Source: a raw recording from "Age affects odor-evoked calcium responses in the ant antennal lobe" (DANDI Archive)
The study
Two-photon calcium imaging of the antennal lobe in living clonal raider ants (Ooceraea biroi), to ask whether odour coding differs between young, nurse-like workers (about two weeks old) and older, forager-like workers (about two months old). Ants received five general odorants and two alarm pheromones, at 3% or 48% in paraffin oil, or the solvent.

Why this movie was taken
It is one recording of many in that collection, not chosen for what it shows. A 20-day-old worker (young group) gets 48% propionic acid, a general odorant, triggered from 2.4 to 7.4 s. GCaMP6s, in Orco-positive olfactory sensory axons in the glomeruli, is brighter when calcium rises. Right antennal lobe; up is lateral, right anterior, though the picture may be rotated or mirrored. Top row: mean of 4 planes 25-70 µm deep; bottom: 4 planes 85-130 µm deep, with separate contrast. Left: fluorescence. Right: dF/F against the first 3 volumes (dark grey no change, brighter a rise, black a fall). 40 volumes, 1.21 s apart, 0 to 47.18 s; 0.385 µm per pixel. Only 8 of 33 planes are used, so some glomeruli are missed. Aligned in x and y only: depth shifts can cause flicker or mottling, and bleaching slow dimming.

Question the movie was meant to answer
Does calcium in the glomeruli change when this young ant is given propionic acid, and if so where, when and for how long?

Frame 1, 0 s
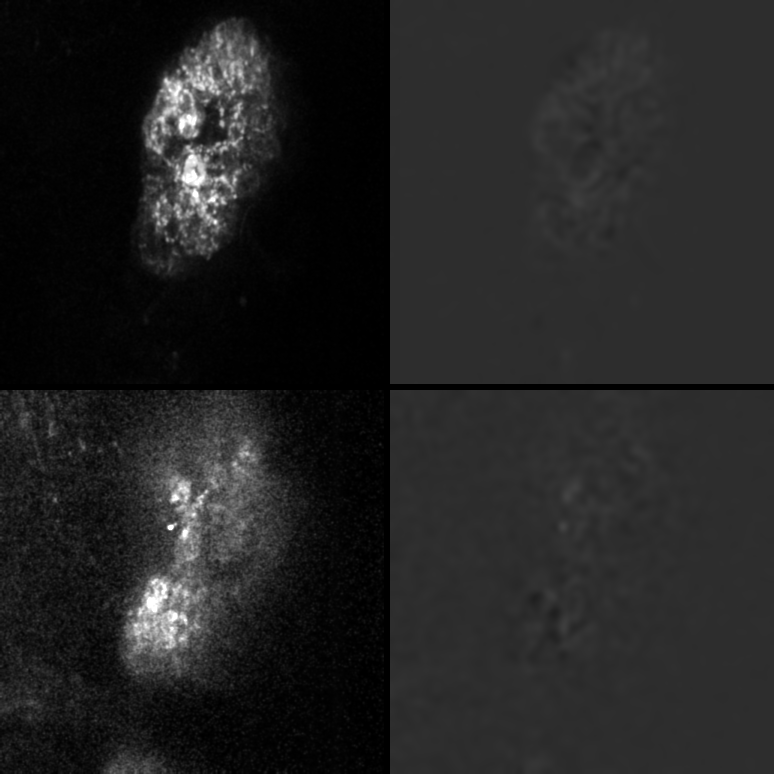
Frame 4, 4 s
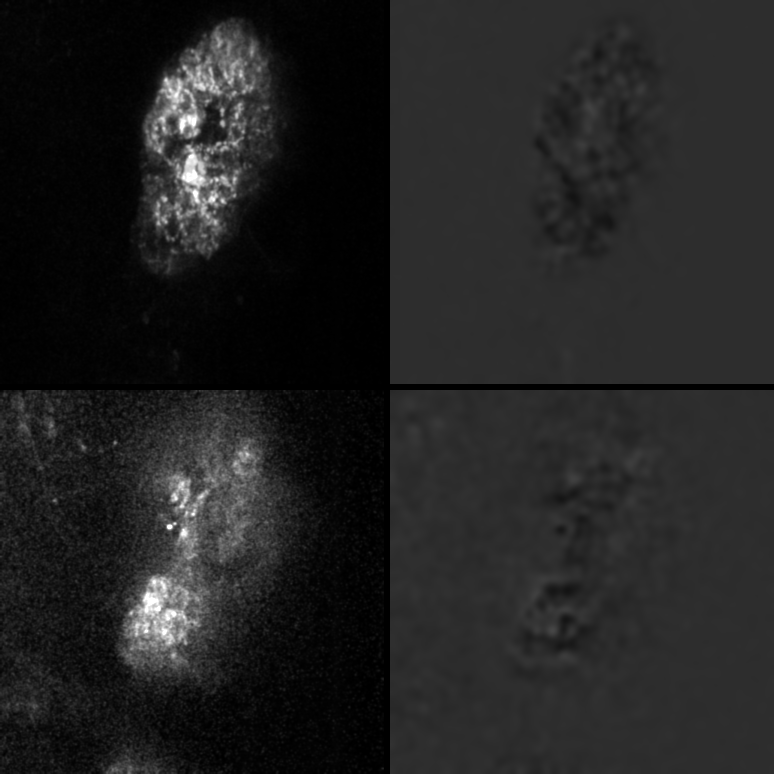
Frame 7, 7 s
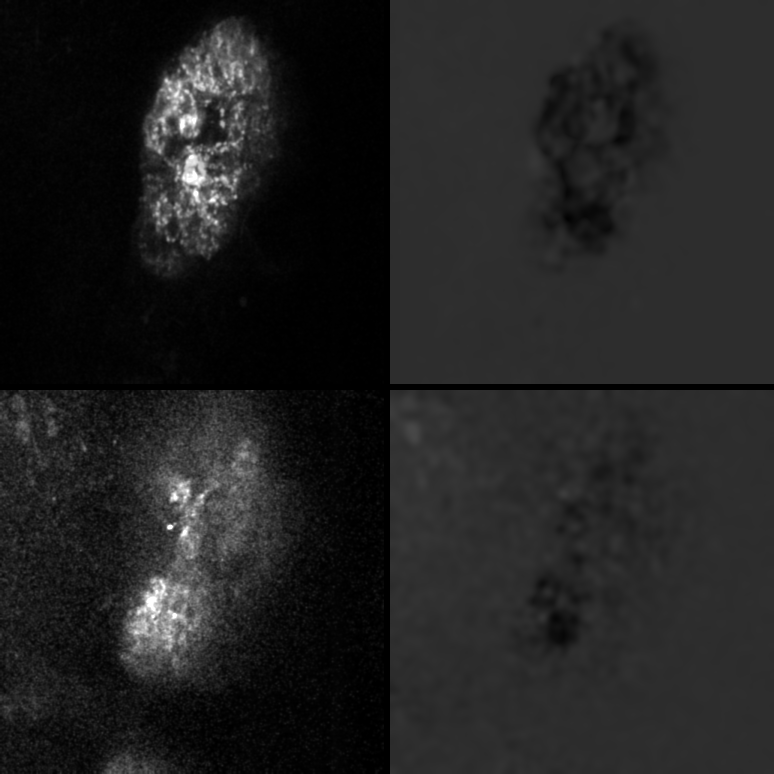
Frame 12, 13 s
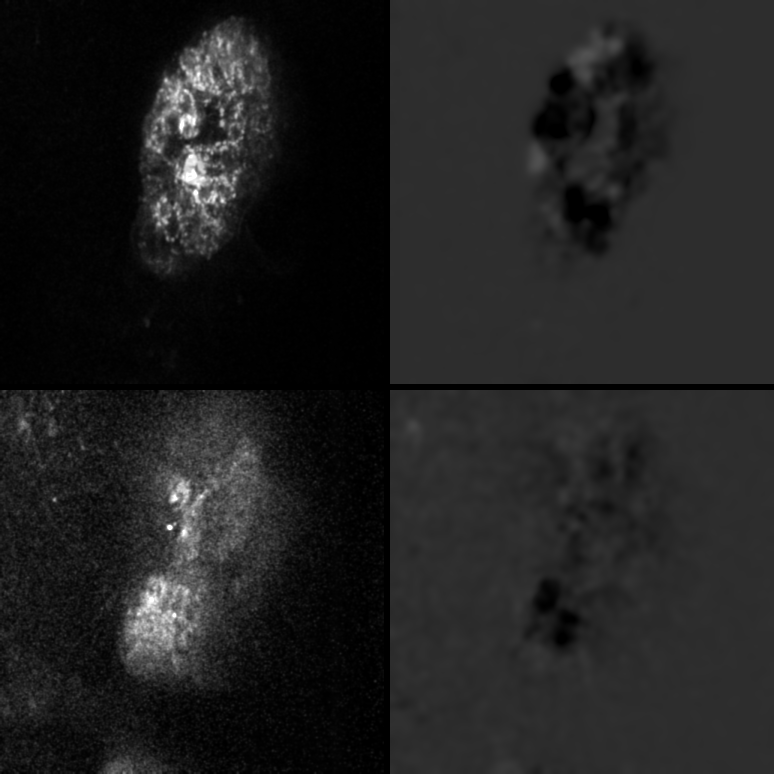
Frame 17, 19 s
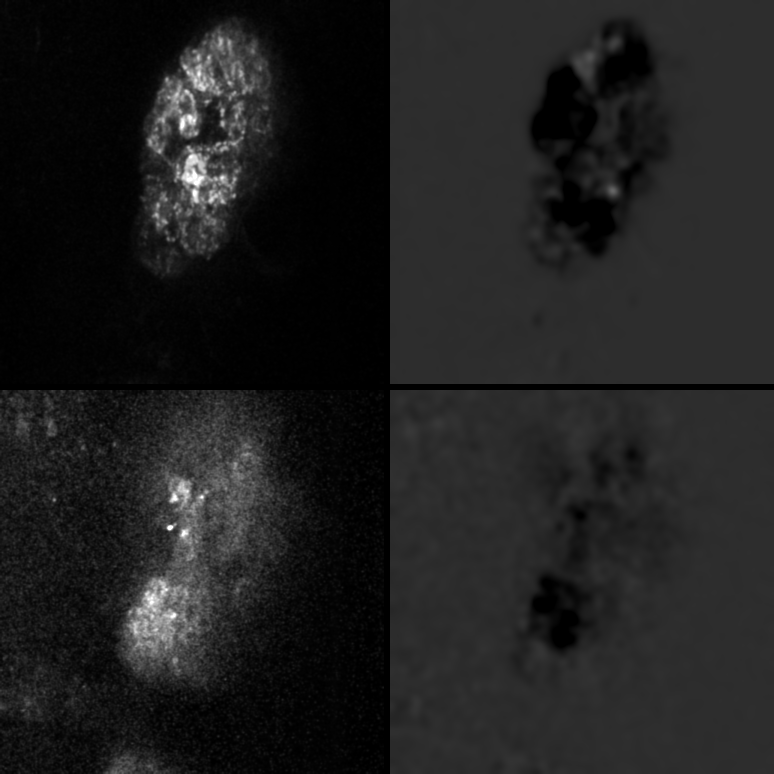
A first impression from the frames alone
One glomerulus-sized input rises at odour offset and peaks 4-6 s after the trigger ends. Seen: sensory terminals brighten in place from about 6-7 s, reach about 85% above baseline at 11-13 s (notes) and are back at baseline by 19 s, while neighbours dim and the lobe edge stays put. Inference: this is the best candidate for a real propionic acid excitation in an Orco-positive input. The late peak could be odour delay, lingering acid, GCaMP6s decay or an off-type response. Orco-positive acid input is notable because other insects detect short-chain acids largely with ionotropic receptors. The notes report it weak in this ant's second acid trial and strong in another ant.

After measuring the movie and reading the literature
A small brain spot brightens to an acid
In a young clonal raider ant given propionic acid, one small spot at the edge of the smell centre briefly brightens about when smell responses in the other recordings do, so it is probably an ordinary smell response rather than a reaction to the smell ending.

What is missing comes first: there is no solvent movie, no full stack and no record of when odour reached the antenna. That acid caused the rise is therefore inferred.

The patch itself is real. At the posterior edge of the superficial panel, a spot 5-9 µm across leaves the noise at frame 7 (7.3 s), is half-risen at 8.2-8.8 s, holds roughly +60 to +99% until about 14.5 s, and is near baseline by 19.4 s. It is the largest transient in the lobe, 0.83 against 0.09 for the next separate site. Neighbouring edges stay still or move inward, and local shift predicts about half the observed intensity. Depth was the serious rival, because the panel averages only 4 planes 15 µm apart and the lobe's structure does alter from frame 9. But frames 18-22, which match the event's structural state at correlations of 0.983-0.990, lack the patch: 118-134 units against 204-237. That makes a depth artefact unlikely without excluding it.

Repetition is modest. A strong rise, +105%, lies where landmark registration alone predicts it in 1 other ant of 2. This ant's second acid trial shows only a weak rise at the registered place, no larger than chance transients in that movie. The remaining ant shows none. With 4-methyl-3-heptanone the registered spot does not rise, though tissue 5 µm away does.

The timing puzzle is largely one of the clock. In the same ant, 5 of 5 pheromone responders examined also first exceed noise at 6 s and peak at 8.5-12.1 s. The paper uses frames 1-5 as pre-response baseline and frames 9-14 as the peak, and states a 3 s delay in redirecting air through the vial. Odour probably arrived at about 5-6 s and ended near 10-11 s, so the rise begins during exposure. An off-response is not supported. The patch is still later than most pheromone responders, but its counterpart in the other ant peaks at 8.5 s, so slowness is not a property of the site.

Acid excitation of Orco-positive input is not new here: the source paper counts propionic acid-responding regions and reports that propionic acid activates glomerulus G4 at both ages. Whether this patch is G4 cannot be told without the figures. In Drosophila, Orco-expressing ab3 neurons give small, Ir25a-dependent propionic acid responses, so the signal need not imply an odorant receptor for acids; no receptor was tested here.

Conclusion: a credible, ordinary odour response of a kind the paper already measures, seen clearly in 2 of 4 acid movies and 2 of 3 ants.

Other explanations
1) Depth shift bringing in a neighbouring glomerulus: about 8%. For: structure changes from frame 9; progressive mottling; the panel averages only 4 planes 15 µm apart, so a patch this small can enter or leave a sampled plane; gross movement can brighten this position. Against: frames in the nearest structural state lack the patch; large residual after component regression; landmark-predicted rise in another ant. Only the full stack would exclude it. 2) Off-response of the sensory axons: about 3%. For: peak after the nominal trigger end. Against: onset at 7.3 s; 5 of 5 pheromone responders share the lag; the counterpart in another ant peaks at 8.5 s. 3) Response to air, pressure or solvent rather than acid: about 5%; no solvent movie. Against: no rise at the registered position in the one pheromone movie. 4) Bleaching, xy drift or noise alone: under 1%. Modifier, untested: slow washout of acid or GCaMP6s decay prolonging the peak.

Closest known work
Nearest: PMC11265976 (opened in passages): same data set and odour; propionic acid excites Orco-positive glomeruli, peak measured at frames 9-14. Left as new: only the location and single-trial time course of one unnamed patch. PMC9020824 (opened in passages): in Drosophila, Orco-expressing ab3 neurons give small propionic acid responses abolished in an Ir25a mutant; same in acid responses of Orco-positive neurons; differs in species, method and genetic test. PMC2841603 (opened in passages): Camponotus projection neurons; some glomerular responses peak several hundred ms after a 1 s stimulus; output neurons, no acid among the odours read. PMC9065313 (abstract only): cockroach Orco-negative neuron tuned to acids, the contrast case. PMC5186757 and PMC6208657 (abstracts only): OFF receptor neurons in cockroach; not matched here. PMC10334690, believed from memory to be the earlier ant imaging study, could not be opened.

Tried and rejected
Edge shift in four bands and local xy misregistration: rejected. Lobe-wide motion and bleaching components and matched structural state: do not account for the patch. Deep planes at the same xy: no signal. Frames 29-31 as a second event: rejected, displaced tissue. Off-response: not supported. Claim that the second trial in this ant is a clear repeat: withdrawn; its 0.20 is matched or exceeded (0.17-0.35) in most other windows of that movie. Claim that the pheromone is without effect near the patch: narrowed, since (151,155) rises to about +0.42. Positive control: the same measure finds clear transients in the pheromone movie. Negative control: the older ant given 3% ethylpyrazine reaches only 0.14 in the odour window, though chance later windows there reach 0.39, still below half of 0.83.

